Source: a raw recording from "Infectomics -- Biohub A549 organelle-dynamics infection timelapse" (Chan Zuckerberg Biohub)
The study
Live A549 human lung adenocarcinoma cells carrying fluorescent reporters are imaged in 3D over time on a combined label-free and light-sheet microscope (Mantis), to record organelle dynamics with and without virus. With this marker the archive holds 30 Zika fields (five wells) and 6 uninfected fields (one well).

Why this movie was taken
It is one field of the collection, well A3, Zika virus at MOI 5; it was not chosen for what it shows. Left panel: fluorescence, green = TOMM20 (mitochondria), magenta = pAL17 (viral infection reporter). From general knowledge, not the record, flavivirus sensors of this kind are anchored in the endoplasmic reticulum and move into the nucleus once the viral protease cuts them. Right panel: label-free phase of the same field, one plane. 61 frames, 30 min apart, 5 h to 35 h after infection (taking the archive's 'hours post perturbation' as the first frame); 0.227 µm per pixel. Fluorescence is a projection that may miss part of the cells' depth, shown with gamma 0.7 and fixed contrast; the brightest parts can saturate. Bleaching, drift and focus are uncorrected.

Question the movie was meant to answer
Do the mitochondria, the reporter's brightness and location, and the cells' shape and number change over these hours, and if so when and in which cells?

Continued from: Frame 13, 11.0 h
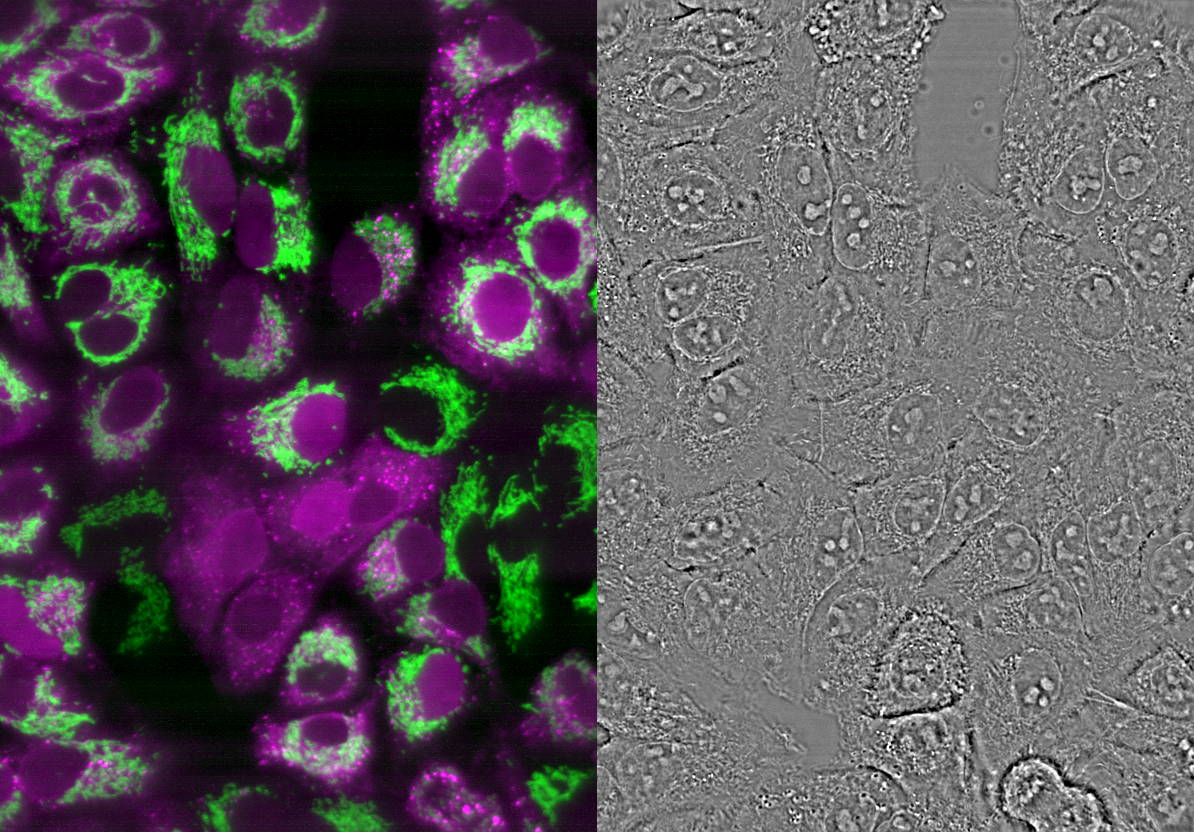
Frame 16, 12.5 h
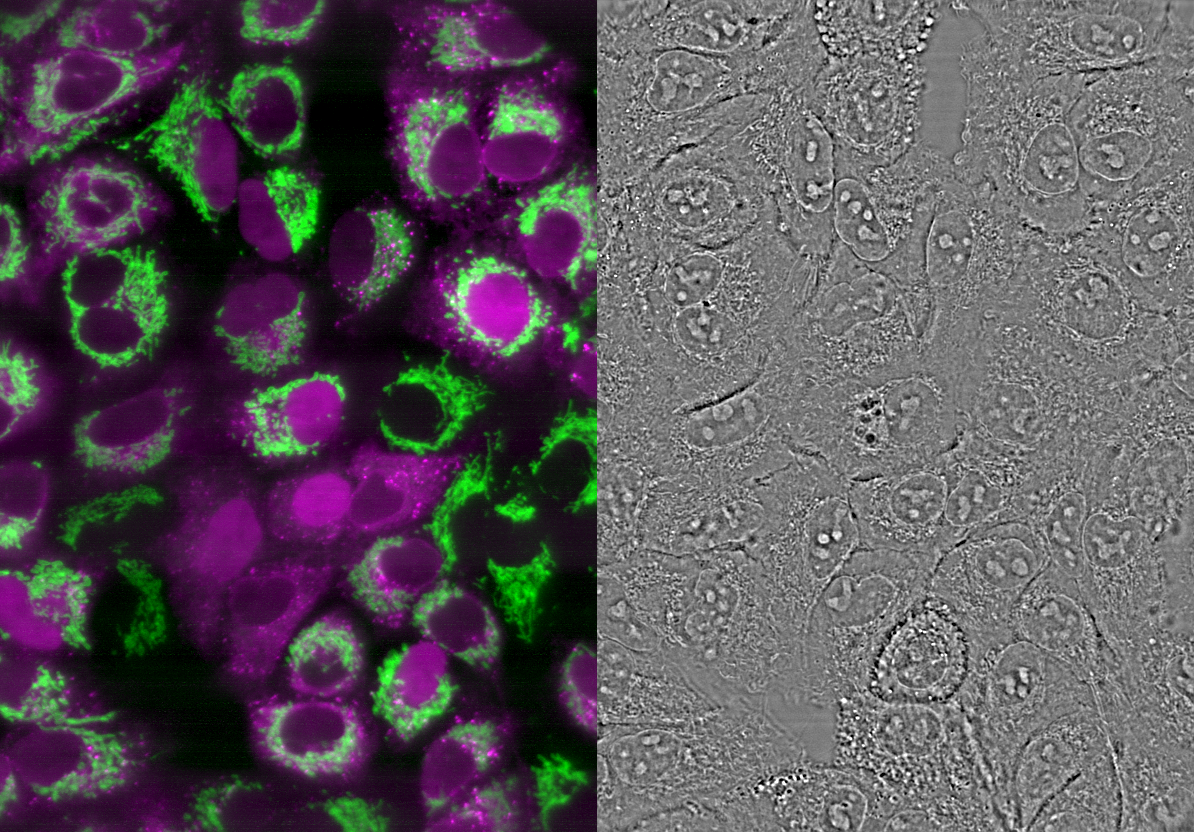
Several cells now show a nuclear pAL17 rise that lasts, the best candidates so far for viral protease activity. In the central TOMM20-poor group, the left nucleus of the touching pair has risen by nearly two thirds since 9.5 h while its newly divided partner stays dim, so overlap fits less well. The leftmost cell of that group follows more weakly, its nucleus filling by 12.0 h. The ringed cell at the right of the layer, not seen to divide, has almost doubled since 8.5 h while its mitochondrial ring holds, so the rise precedes any obvious mitochondrial collapse. The one-sided cell near the lower edge joins them, as does the cell just above the central group. In two uninfected fields the brightest nuclei only dim over these hours, which favours cleavage over simple accumulation. A comparable ER-anchored sensor begins entering nuclei about 8 h into dengue infection (PMC9640912).

The cell above the group abruptly gains a cluster of vacuole-like bodies by 12.5 h among its short mitochondria. Zika causes ER-derived vacuoles in other cells, but macropinosomes are equally plausible.

The two-lobed cell became two flattened daughters with pAL17-positive nuclei, confirming cytokinesis. A ruffled protrusion entered the upper gap, now narrower. The granular cell's mitochondria ring its nucleus again, so its cap was reversible.

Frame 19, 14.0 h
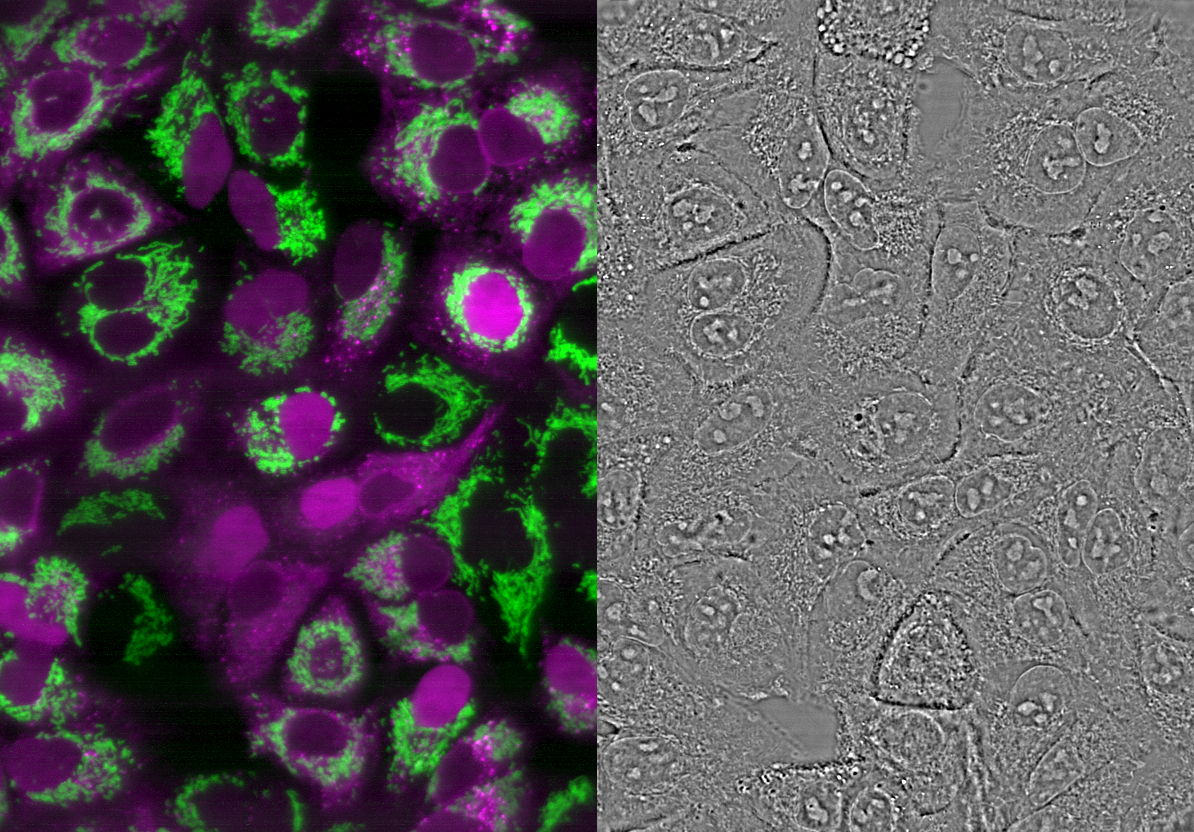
The vacuole-like bodies in the cell above the central group were transient: the cluster becomes fewer, larger bodies at 13.0 h, one by 13.5 h and almost nothing by 14.0 h. Fusion and shrinkage of macropinosomes explain this better than progressive viral ER vacuolation. That cell's mitochondria nevertheless remain as beads and clumps beside a bright pAL17 nucleus, so fission or swelling may be developing independently.

The three candidate infected nuclei have held their signal. The right-hand ringed cell is strongest, near the display limit, and its mitochondria pack closely around the nucleus without collapsing. In the touching pair, the dim-nucleus partner keeps pAL17 in its cytoplasm and extends a tapering process by 14.0 h. It expresses reporter yet does not accumulate it in the nucleus, so expression alone cannot explain the pair's difference; cleavage remains plausible.

Mitochondria also move to one side of the bright nucleus below the group, but dim-nucleus neighbours do the same. The TOMM20-only daughters stay pAL17-dark with filamentous mitochondria, while cells continue spreading into the upper gap.

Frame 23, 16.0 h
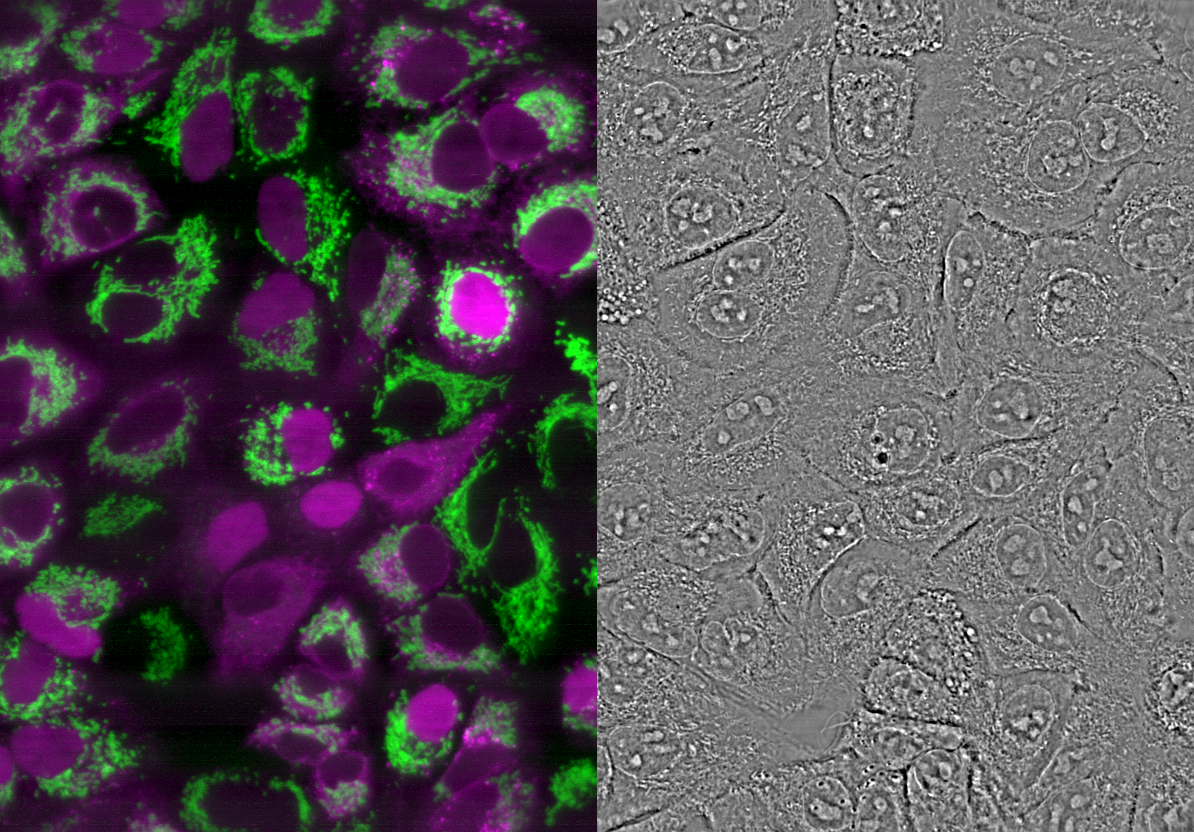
Two cells bordering the lower gap complete mitosis almost in step. The granular, ruffled cell rounds into a smooth sphere by 14.5 h, while its neighbour below is already elongated, probably in late mitosis or cytokinesis. By 15.0 h each has given two daughters with mitochondria drawn into rings, and by 16.0 h these are flattening, some still rough-edged. The granular cell was therefore able to divide, so my suggestion of stress or infection now carries less weight.

The right-hand ringed cell's nucleus is the strongest pAL17 signal and stays near the display limit, which may hide any further rise. Its TOMM20 ring looks more broken into short pieces by 16.0 h, possibly early fission. The beaded-mitochondria cell above the central group holds its bright nucleus, but two dense bodies show again in phase, so its vacuole episode was not fully over. The dim-nucleus partner still keeps pAL17 mainly cytoplasmic.

Spreading cells have closed the upper gap and nearly covered the lower.

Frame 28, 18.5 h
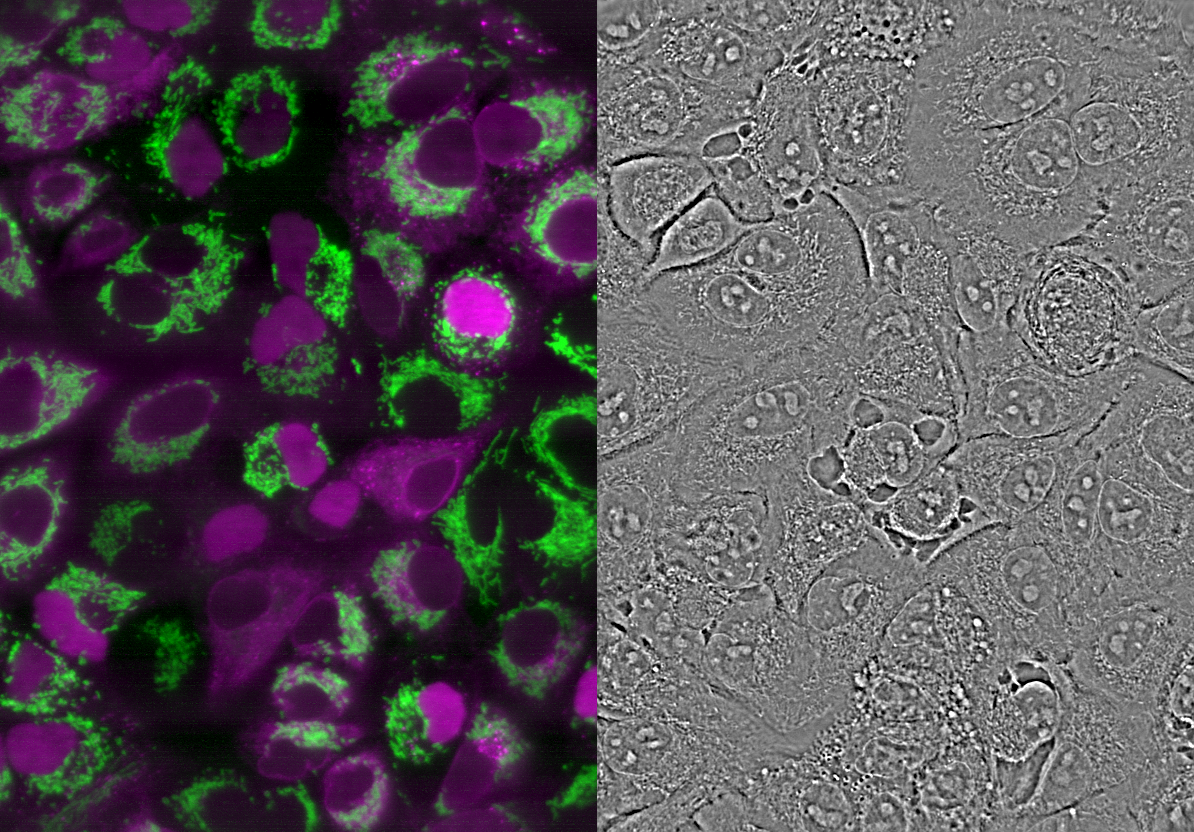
Some cells with strong nuclear pAL17 now show cytopathic change. At 18.0 h the beaded-mitochondria cell and the bright-nucleus member of the touching pair contract together, and by 18.5 h smooth, empty-looking pockets surround them, crossed by probable retraction fibres. The pockets lack both reporters and most phase texture, so they are probably gaps pulled open in the thin cell edge, though large vacuoles fit too. A bright-nucleus cell near the lower edge also pulls away from its neighbours. Unlike mitotic cells, they keep bounded pAL17 nuclei with visible nucleoli, though the upper two nuclei shrink. Early virus-induced injury is plausible, but retained reporter argues against lysis.

At the lower left, a bright nucleus has bent around a round, pAL17-poor zone bordered by short mitochondria. Zika replication complexes gather on one side of the nucleus in A549 cells (PMC13288479), so a replication compartment may be pressing on it; a large vacuole is the alternative.

The right-hand ringed cell rounds into a granular dome from about 17.5 h, its TOMM20 network now short pieces: nuclear pAL17 rose hours before this remodelling.

The dim-nucleus partner stays spread, and the leftmost bright nucleus has not contracted, so reporter level alone does not set the timing. Pockets also flank a moderately pAL17-positive cell at upper left, while its neighbour rounds and divides. The beaded cell's vacuoles recurred at 17.0 h, weakening my benign macropinosome reading.

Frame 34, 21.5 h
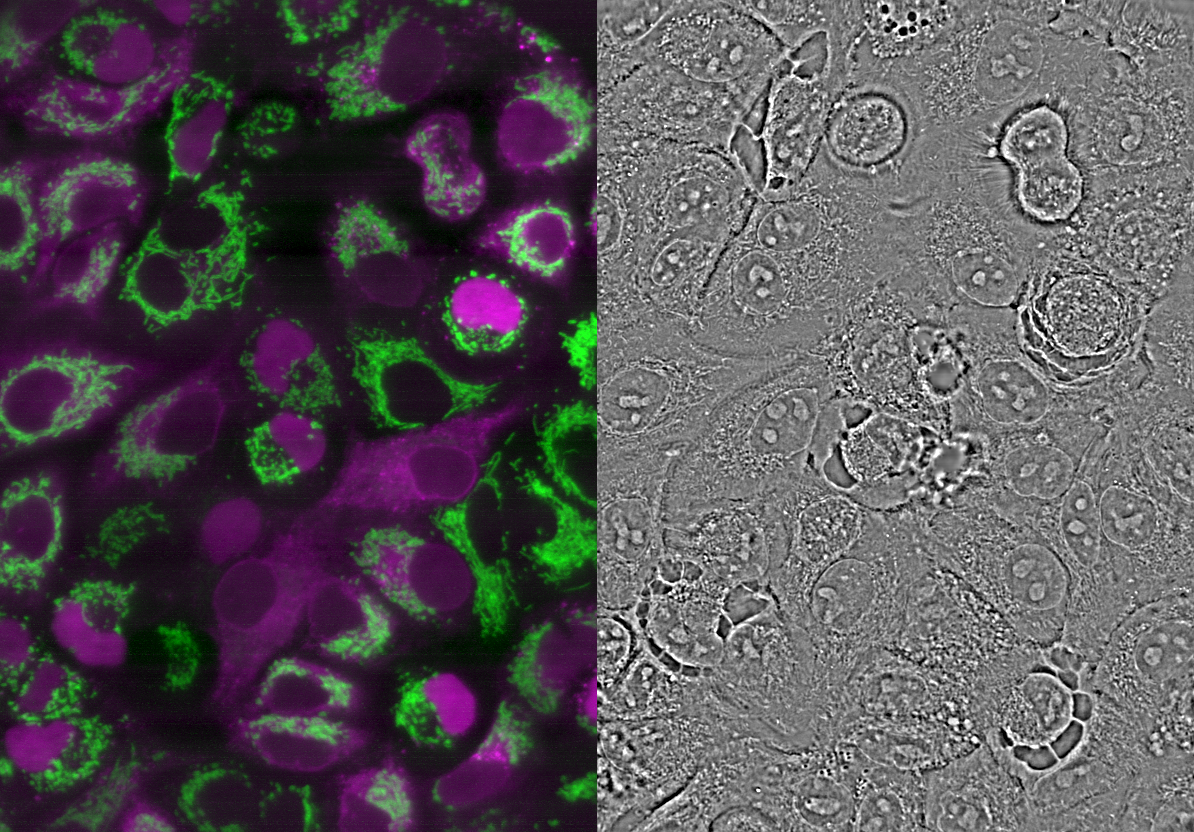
Infection-like damage has now become cell death in a minority of cells. The bright-nucleus member of the touching pair and the compact, TOMM20-rich cell above the central group both keep bounded pAL17 nuclei at 20.0 h. By 20.5 h both have lost their fluorescence and left blebbed remains in phase. The upper cell's mitochondria had already packed into a shrinking mass, whereas the pair member had largely closed the pockets around it just before. Losing both reporters within half an hour suggests membrane rupture, perhaps after apoptosis; virus is plausible but unproven.

Reporter brightness does not set the order: the strongest nucleus, in the right-hand rounded cell, persists with its short mitochondria, as does the contracted beaded cell. Retraction pockets now also encircle a bright-nucleus cell at lower left, and more surround the lower-edge one. The leftmost central nucleus has faded by over a third from its peak, more than its dim neighbours, without contracting.

Meanwhile the dim-nucleus partner survives, and division continues: one TOMM20-rich cell at upper left has been round since 20.5 h, already longer than earlier mitoses here; another is in cytokinesis, and a right-edge cell has divided and re-formed a mitochondrial ring.

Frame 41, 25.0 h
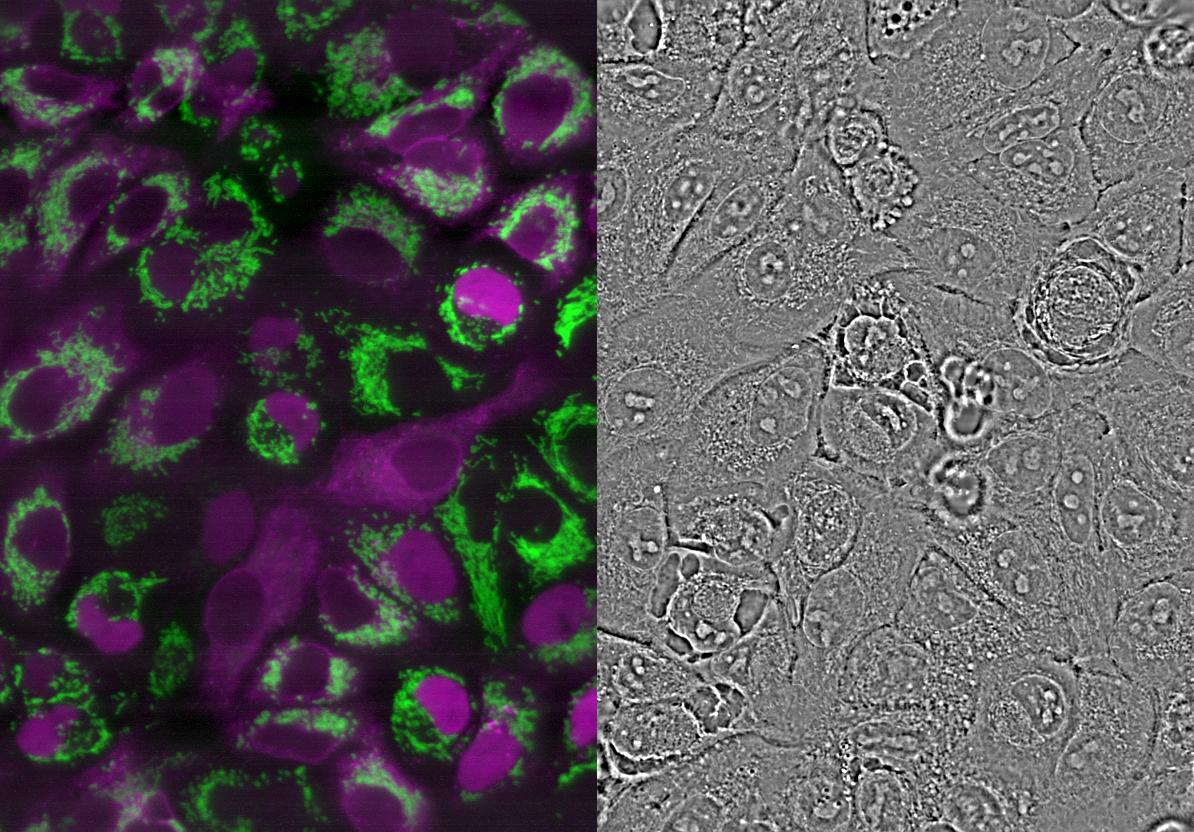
Damage in bright-nucleus cells is taking different courses, not one steady slide to death. The lower-edge cell has refilled the pockets around it by about 24 h and lies flat, with its nuclear pAL17 and mitochondria retained. The beaded cell in the central cluster also closes its pockets and flattens by 23.5 h, so contraction was partly reversible. By contrast, the neighbour just above it, with sparse short mitochondria, contracts in its turn and its nuclear pAL17 fades, and a round, signal-poor body, perhaps a vacuole or a replication compartment, indents its nucleus. The lower-left cells remain retracted, and the right-hand rounded cell persists with short mitochondria.

Nuclear pAL17 rises in several spread cells toward the lower right, about doubling in some, although bleaching works against it. Later protease activity is the likelier cause, while the dim-nucleus partner stays mainly cytoplasmic. One of these lower-right cells was born in the 11.0 h division, so recent division does not prevent a later rise.

Most divisions still finish normally, but the weakly pAL17-positive cell at upper left stays round for two hours, from 20.5 to 22.5 h, where earlier mitoses took an hour or less. Its daughters, apparent by 23.0 h, remain small with short, ringed mitochondria and blebbed edges. Earlier daughters spread within an hour, so these may be failing; infection or a faulty mitosis could explain it.

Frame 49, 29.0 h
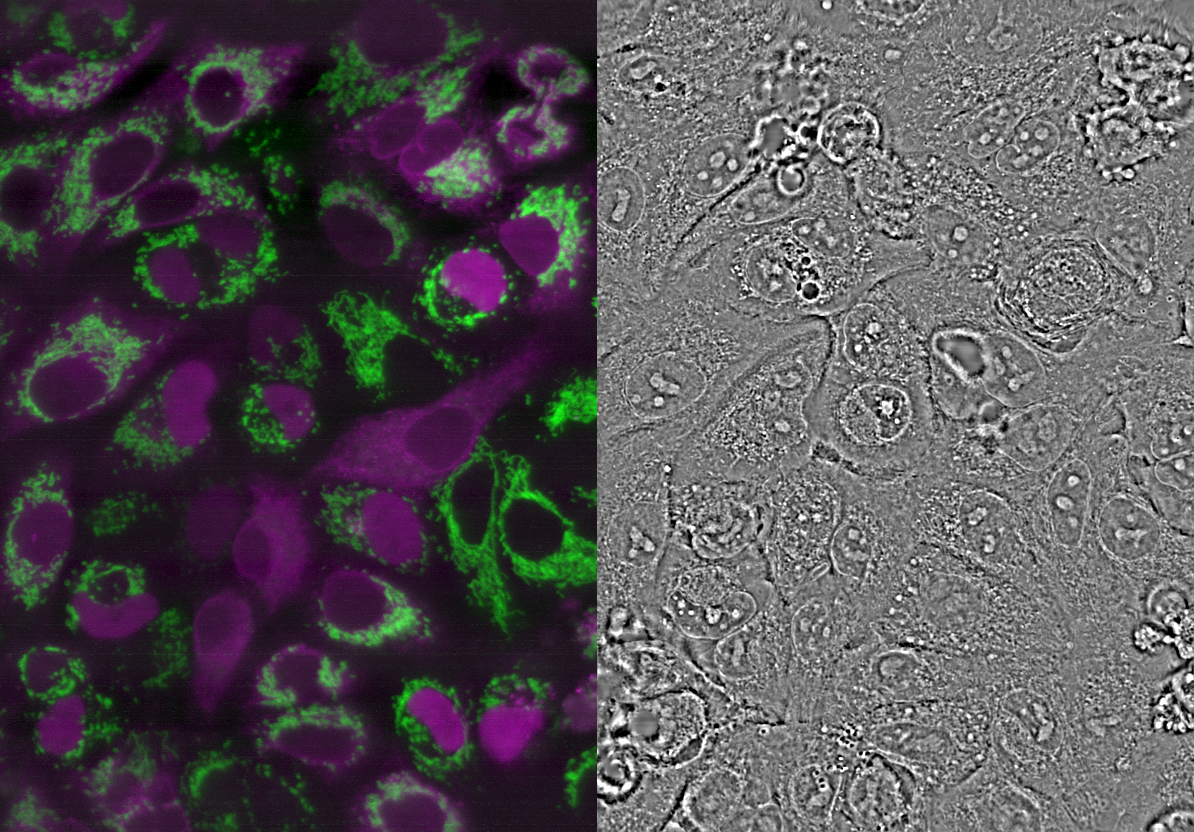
Recovery and death now run in parallel among bright-nucleus cells. The fading neighbour of the beaded cell and one retracted lower-left cell refill the pockets around them by about 27 h, so their retraction too was reversible. But the upper-left cell that had earlier recovered from its pockets loses its reporters at about 26.5 h and is blebbed remains by 27.0 h, and two bright-nucleus cells at the right edge break down at 27.5 and 28.5 h. Respreading is therefore no guarantee of survival.

The right-hand rounded cell keeps its nuclear pAL17, though dimmer, and its short mitochondria. The lower-left nucleus still curves around its signal-poor zone. In a spread cell to the left of the beaded one, nuclear pAL17 rises from about 24 h and the nucleus becomes notched by 28 to 29 h. Zika replication complexes cluster beside the nucleus in A549 cells (PMC13288479) and could press on it, though vacuoles remain possible.

Beside the right-hand rounded cell, a neighbour's mitochondrial ring becomes one-sided without a nuclear pAL17 rise, so it is a weak candidate.

Division persists: a TOMM20-poor cell with mainly cytoplasmic pAL17, the dim-nucleus partner's sister from the 9.0 h division, rounds with a probable metaphase plate at 27.5 h and forms two daughters by 28.0 h. At upper right, a large ringed cell is now two ruffled lobes, probably in cytokinesis. The TOMM20-only cells stay filamentous and pAL17-dark.

